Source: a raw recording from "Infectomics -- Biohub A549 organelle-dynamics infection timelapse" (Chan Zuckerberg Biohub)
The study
Live A549 human lung adenocarcinoma cells carrying a fluorescent organelle reporter are imaged in 3D over time on Mantis, a combined label-free and light-sheet microscope, uninfected or infected with Zika or Dengue virus.

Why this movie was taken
It is one of 12 Dengue fields (MOI 5, wells B2 and C4) filmed with this marker, alongside 12 uninfected fields (B1, B4), to record organelle and cell dynamics during infection. It was not chosen for what it shows. Top panel: green = SEC61B (endoplasmic reticulum). The listed viral sensor (magenta) shows only background in this well, so the cells appear to lack it and no channel tells which cells are infected. Bottom panel: label-free phase of the same field, one plane. 50 frames, 26.6 min apart, from 3.5 to 25.24 h after infection (taking the archive's time as the first frame). 0.182 µm per pixel. Fluorescence is a projection that may not span the full cell depth, with gamma 0.7 and fixed contrast; the brightest parts can saturate. Bleaching, drift and focus are uncorrected. Fields of one well may overlap, so they are not independent replicates.

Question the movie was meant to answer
Do the ER signal, cell shape, behaviour or survival change over this period after Dengue virus is added, and if so when and in which cells?

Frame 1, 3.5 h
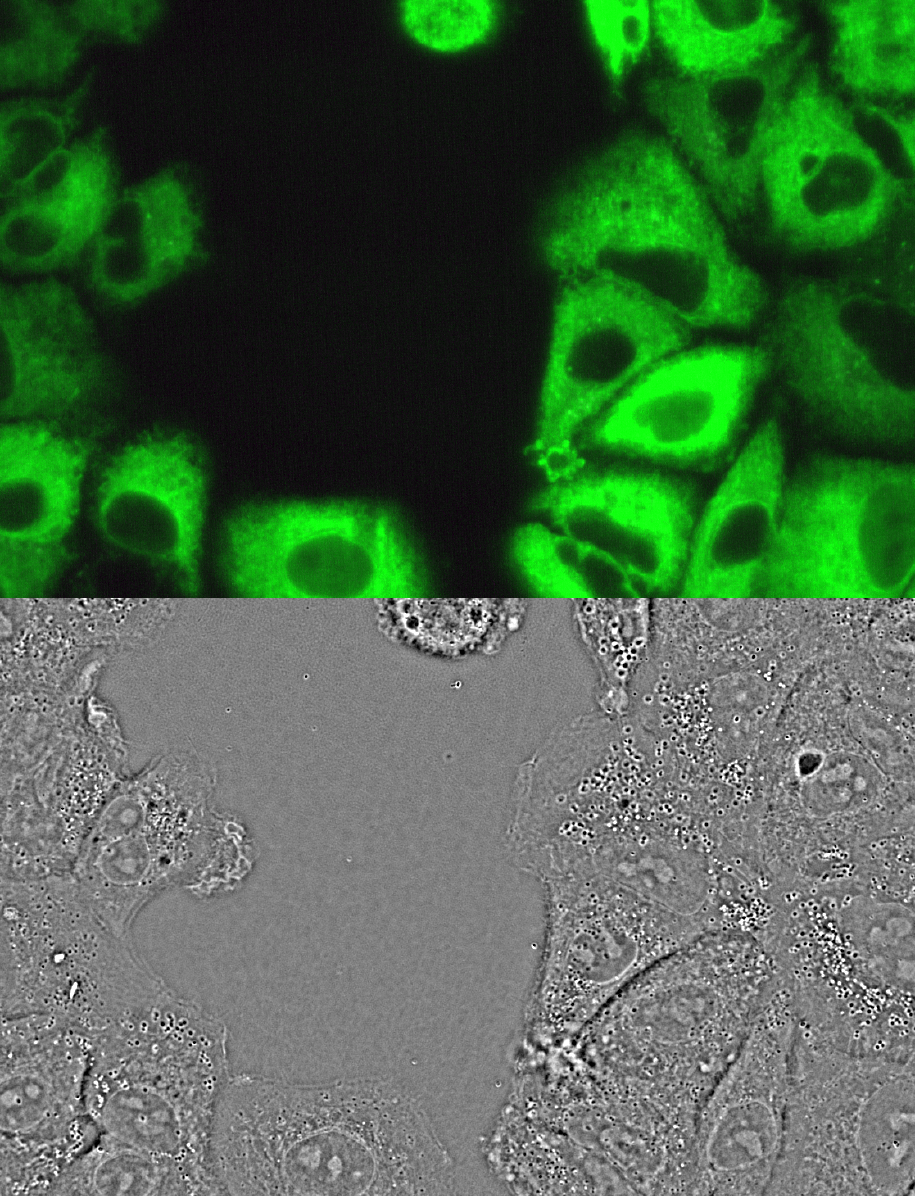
These A549 cells are lung epithelial cells, each carrying an endoplasmic reticulum (ER) marked by SEC61B, a subunit of the translocon through which new secretory and membrane proteins enter the ER. Dengue depends on this organelle: in other work, its genome is translated as a polyprotein threaded into ER membrane, which is then remodelled into replication vesicles and virus assembly sites. The movie asks whether that load shows up as changed ER, shape, movement or survival.

At 3.5 h the cells look largely intact, as expected when entry and first translation are probably only beginning. The ER fills the cytoplasm around dark nuclei, and phase shows distinct nucleoli and clusters of perinuclear granules, possibly lipid droplets or vesicles. SEC61B varies severalfold between neighbours, so this early brightness more likely reflects reporter expression than infection. The cells border an open gap, and some spread thin, ER-poor lamellae into it.

A few cells already differ. One at the top of the gap is rounded and bright, either mitotic or dying; an ER-rimmed vacuole indents another's nucleus; and a ring of SEC61B-positive blebs sits at the gap edge, perhaps a cell fragment. These are baseline features, and none identifies an infected cell.

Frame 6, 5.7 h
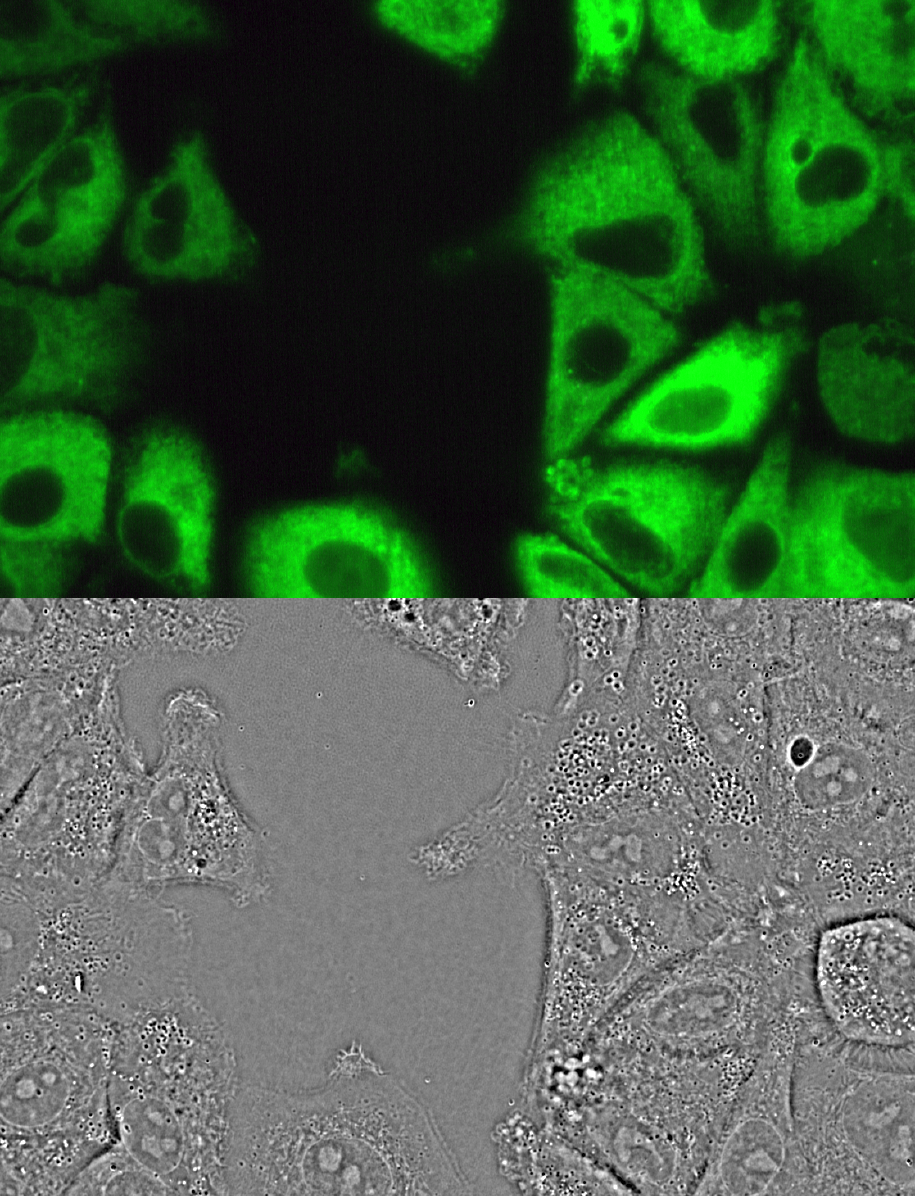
The A549 cells are still mobile and apparently cycling, with no clear ER change attributable to Dengue. The clearest event is a dim, flat cell inside the sheet beside the gap: it stays spread through 5.3 h, then rounds up within one frame interval. While still spread its nucleus is already lobed, with a SEC61B line dividing it at 4.8 h and a narrow waist at 5.3 h. By 5.7 h its smooth nuclear outline is gone and SEC61B fills a disc except for an irregular dark patch. Phase shows fine radial fibres still tying it to the substrate. Together these suggest mitotic entry, with the ER probably excluded from the chromosome area, although rounding before death is not ruled out until it divides or fragments.

The rounded cell at the top of the gap has since spread and put out lamellae, which argues against the earlier suggestion that it was dying; no division was seen.

Gap-edge cells extend and redirect protrusions between frames, and some ER enters one of these at 5.3 h. The nucleus-indenting vacuole and the bleb cluster persist, so neither is a new response.

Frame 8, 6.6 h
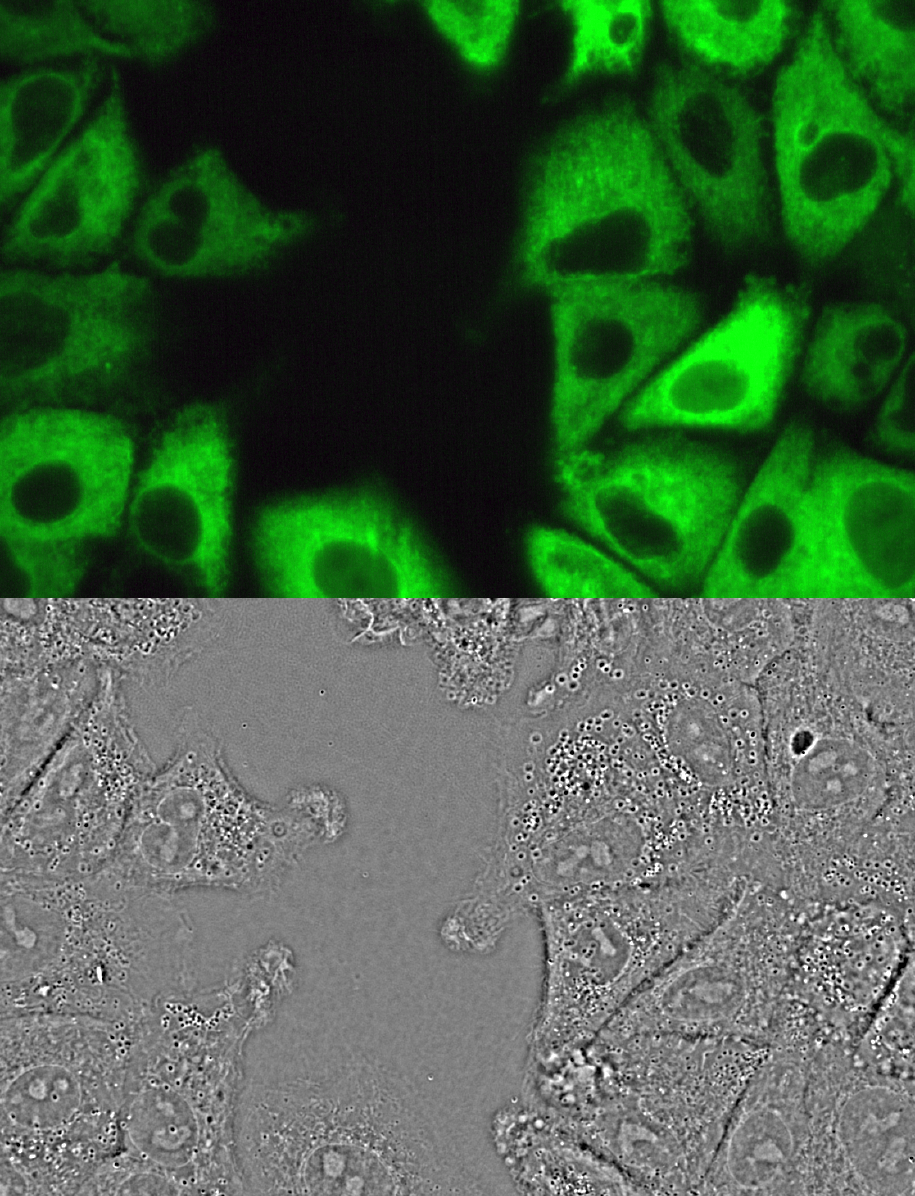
The rounded cell in the sheet has divided, so its rounding was mitosis, not death. At 6.2 h it is indented and elongated, with no clear nucleus and an irregular, bulging outline in phase, as expected around anaphase or cytokinesis. By 6.6 h a straight boundary separates two daughters, and both are already flattening. In the daughter fully in view, SEC61B again surrounds dark areas, one larger and one smaller, consistent with ER-derived membrane enclosing the chromosomes as the nuclear envelope reforms. The smaller area could be a nuclear lobe or a vacuole. This cell completed division after virus was added, but its infection status is unknown.

At the gap edge, cells keep steering by replacing protrusions. The isolated-looking left cell swaps its upper lamella for one pointing into the gap, with some ER following into its base by 6.6 h, while the opposite cell's long lamella withdraws and a short, rounded one appears. The gap remains open. The vacuole and bleb cluster persist, and no ER change attributable to Dengue is evident.

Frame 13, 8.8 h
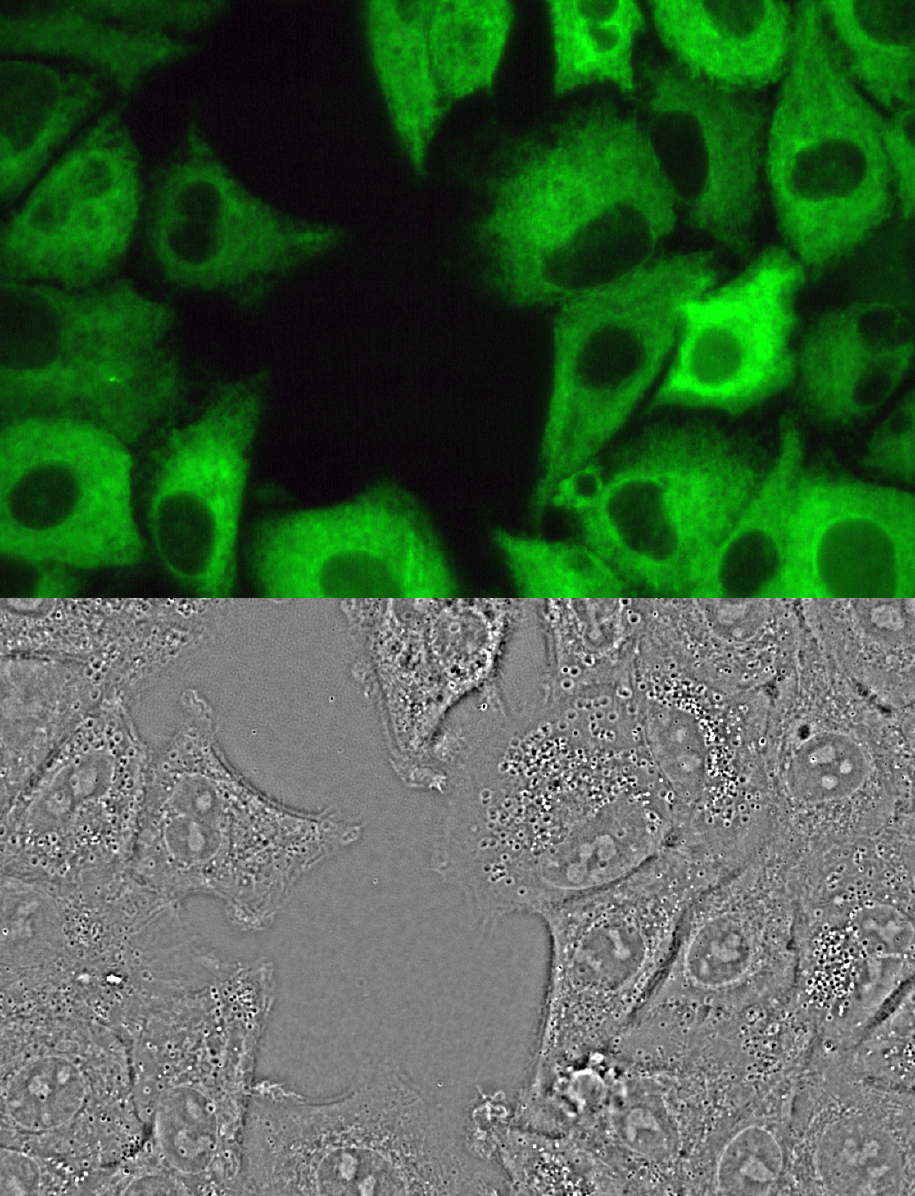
The A549 cells are still spreading and remodelling their contacts, with the ER following cell shape and no change that points to Dengue. Two neighbours at the top of the gap advance into it, one drawing ER into a long tapered front. The granule-rich cell at the gap edge spreads a broad, thin lamella, with sparse ER extending into its base, as expected if actin-driven spreading leads and microtubule-based ER extension follows.

The brightest SEC61B cell retracts its long pointed end between 8.4 and 8.8 h, probably by detaching adhesions and contracting. Its nucleus and nucleoli stay visible, so this is neither mitotic rounding nor clear death, and its ER signal probably looks more concentrated partly because the cell is more compact.

The nucleus-indenting vacuole, called persistent earlier, has shrunk and lost its distinct ER rim. The daughter followed since division has flattened further and nucleoli are visible again; both ER-bordered dark areas remain, so a lobed nucleus is still possible. The bleb cluster now surrounds a larger dark centre, suggesting swelling debris or a vacuole.

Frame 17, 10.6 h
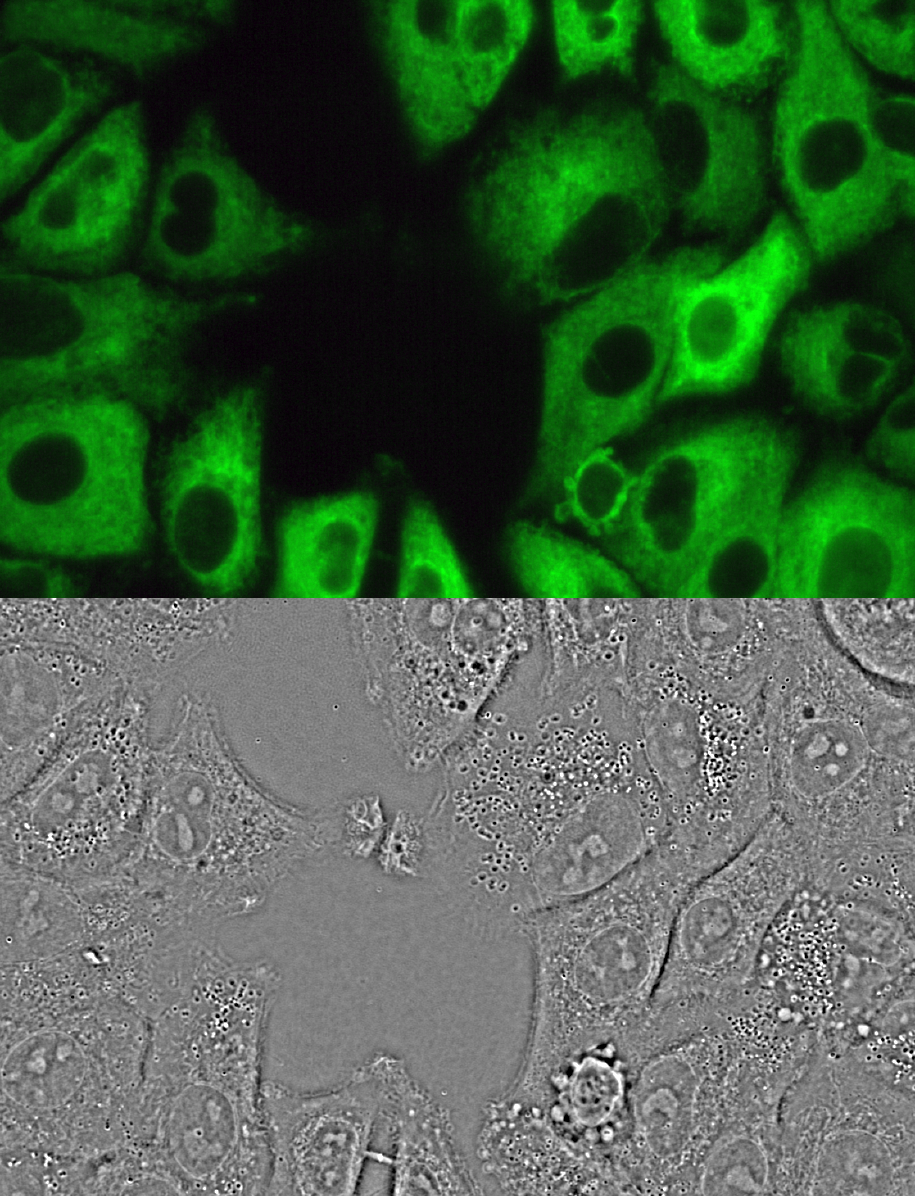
A second A549 cell completes mitosis after virus addition, so Dengue exposure has not stopped cycling across this field. At the lower gap edge it rounds by 9.3 h, with SEC61B around a central area crossed by some ER, and stands on retraction fibres at 9.7 h. By 10.2 h it is two spread daughters. A thin bridge still joins them at 10.6 h, probably midbody-containing and awaiting abscission, and a nucleus is visible again in the left daughter.

The brightest cell extends a pointed end again as its SEC61B signal looks less concentrated, supporting the earlier compaction explanation. Facing protrusions approach across the gap; spiky, ER-poor structures between them are probably ruffles, although debris is possible.

The granule-rich cell with two ER-bordered dark areas draws in by 10.2–10.6 h, with rounded bodies at its margin. This could be blebbing or retraction; death or infection is not established. The bleb cluster's dark centre is larger overall, favouring a swelling vacuole or fragment.

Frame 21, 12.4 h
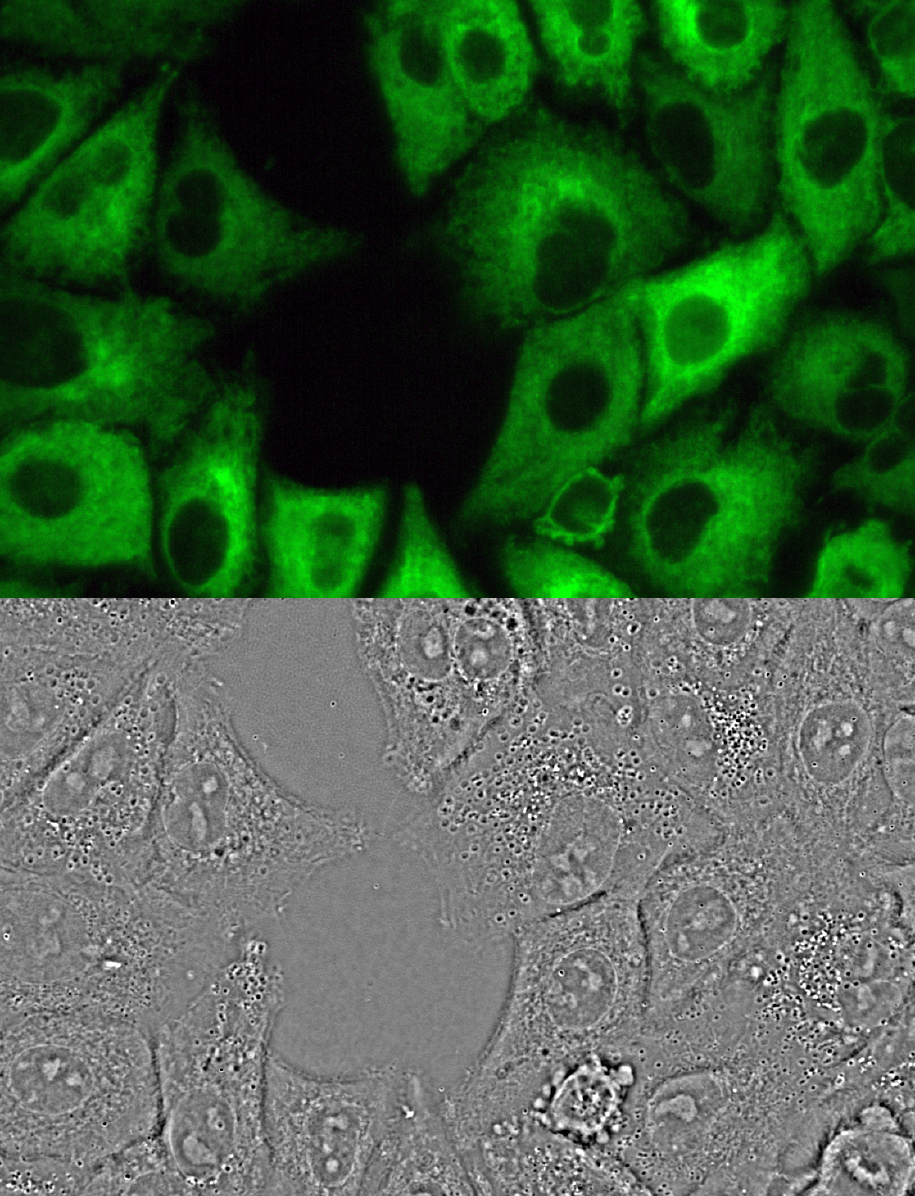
The A549 cells keep closing the gap by protrusion, and a new cell rounds up without its fate being clear. That cell, at the lower right, is spread until 11.5 h, has a smooth, drawn-in edge at 11.9 h, and by 12.4 h is compact with bulges in phase and only a small, irregular SEC61B-poor area. Mitosis would fit this speed, as in the earlier divisions, but the bulging margin also fits blebbing before death. Another cell, cut off by the field edge beyond the cell that carried the nucleus-indenting vacuole, probably does divide: it is round at 10.6 h, crossed by a boundary at 11.0 h and flat again by 11.5 h.

At the gap's narrow point, facing lamellae nearly meet. The spiky structures there are gone by 11.0 h, while similar ones come and go at other cell edges, favouring short-lived actin ruffles over debris. ER extends farther into the left cell's tip.

The latest daughters' bridge is faint and short at 11.0 h and no longer visible by 11.5 h, consistent with abscission, though one focal plane could miss it. The granule-rich cell with two ER-bordered dark areas stays attached and extends again, arguing against imminent death. The bleb cluster has stopped enlarging. No ER change points specifically to Dengue.

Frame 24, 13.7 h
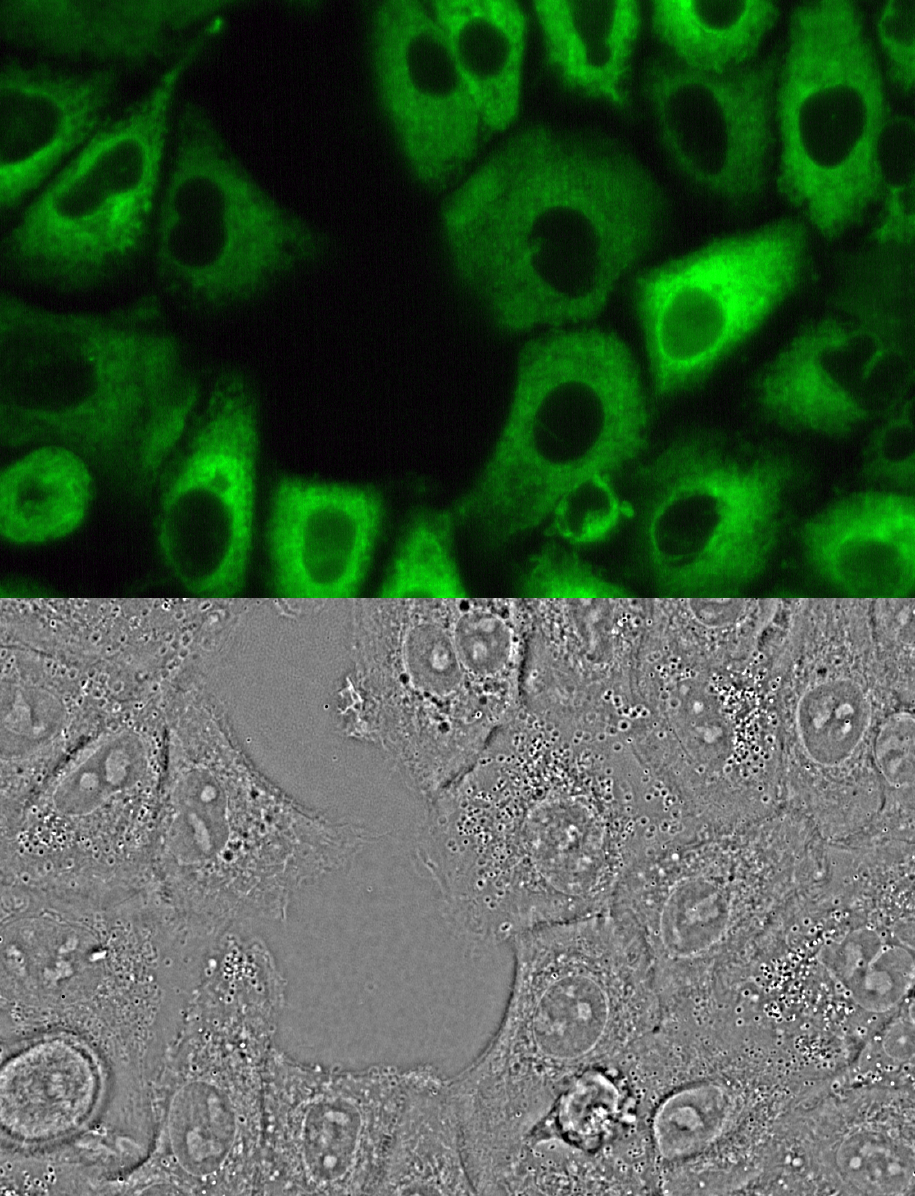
The A549 cells are still cycling and another is probably entering mitosis. The lower-left cell is spread with a clear nucleus at 12.8 h, draws in by 13.3 h, and by 13.7 h is a smooth disc in which SEC61B surrounds only a small, irregular ER-poor area. Its speed and form match the earlier mitotic roundings, but no division is visible yet.

The lower-right cell instead flattens by 12.8 h and regains a distinct nucleus, so its bulges were not terminal blebbing. It may be a daughter whose sister lies out of view, but division was not seen.

In the granule-rich former daughter, phase now shows adjoining nucleolus-containing profiles where SEC61B draws dividing lines, favouring a lobed or multiple nucleus. SEC61B-positive lines in two other nuclei suggest envelope folds. The large gap-edge cell's ER looks more even, though a focus shift could contribute.

The bleb cluster's cavity partly fills with ER signal, then shrinks. The gap stays open, with no clear Dengue-specific change.

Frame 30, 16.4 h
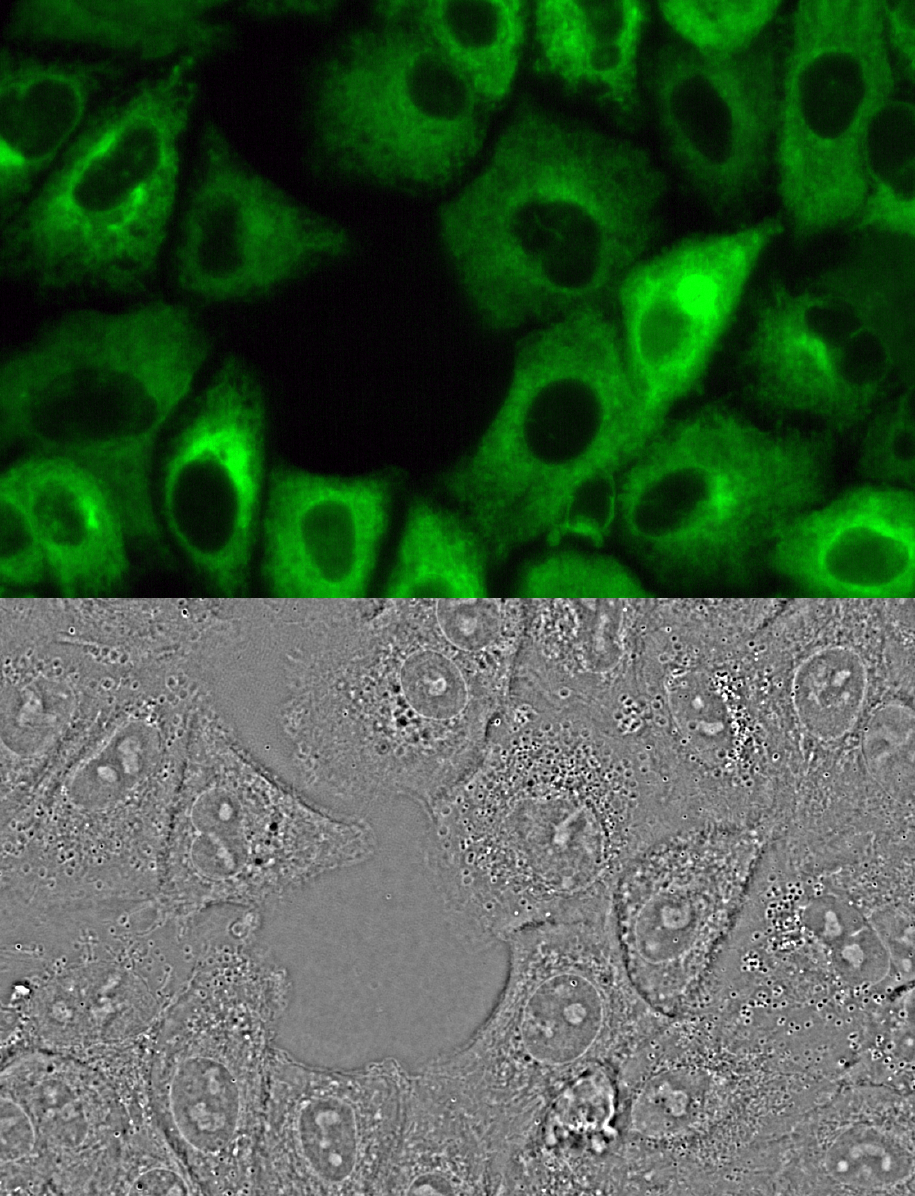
The brightest A549 cell now reorganises its ER locally, giving the first plausible candidate for a Dengue effect. A diffuse SEC61B-rich zone beside its nucleus, on the side of its pointed end, sharpens from about 14.1 h into a dense, rounded patch of roughly 55–60 µm² by 16.4 h. Its nucleus and nucleoli remain, but phase shows a sharper, probably thicker margin. In other work, Zika and Dengue viruses concentrate ER beside the nucleus in large replication compartments, 50–300 µm² for Zika [PMC10754076]; reporter overexpression, ER stress or local thickening could do the same, and saturation hides the patch's internal structure. ER also concentrates on one side of the nucleus in several neighbours, including the granule-rich former daughter; these are dimmer overall but stand out against their own cytoplasm. None is shown to be infected.

The lower-left rounded cell has split into two adjoining profiles by 14.1 h, both spreading from 14.6 h with nuclei visible, so it completed mitosis. The upper gap-edge cell advances a broad lamella, with ER filling much of it, so migration continues. The bleb cluster loses much of its ER signal, favouring a degrading fragment, though it could also be leaving focus.

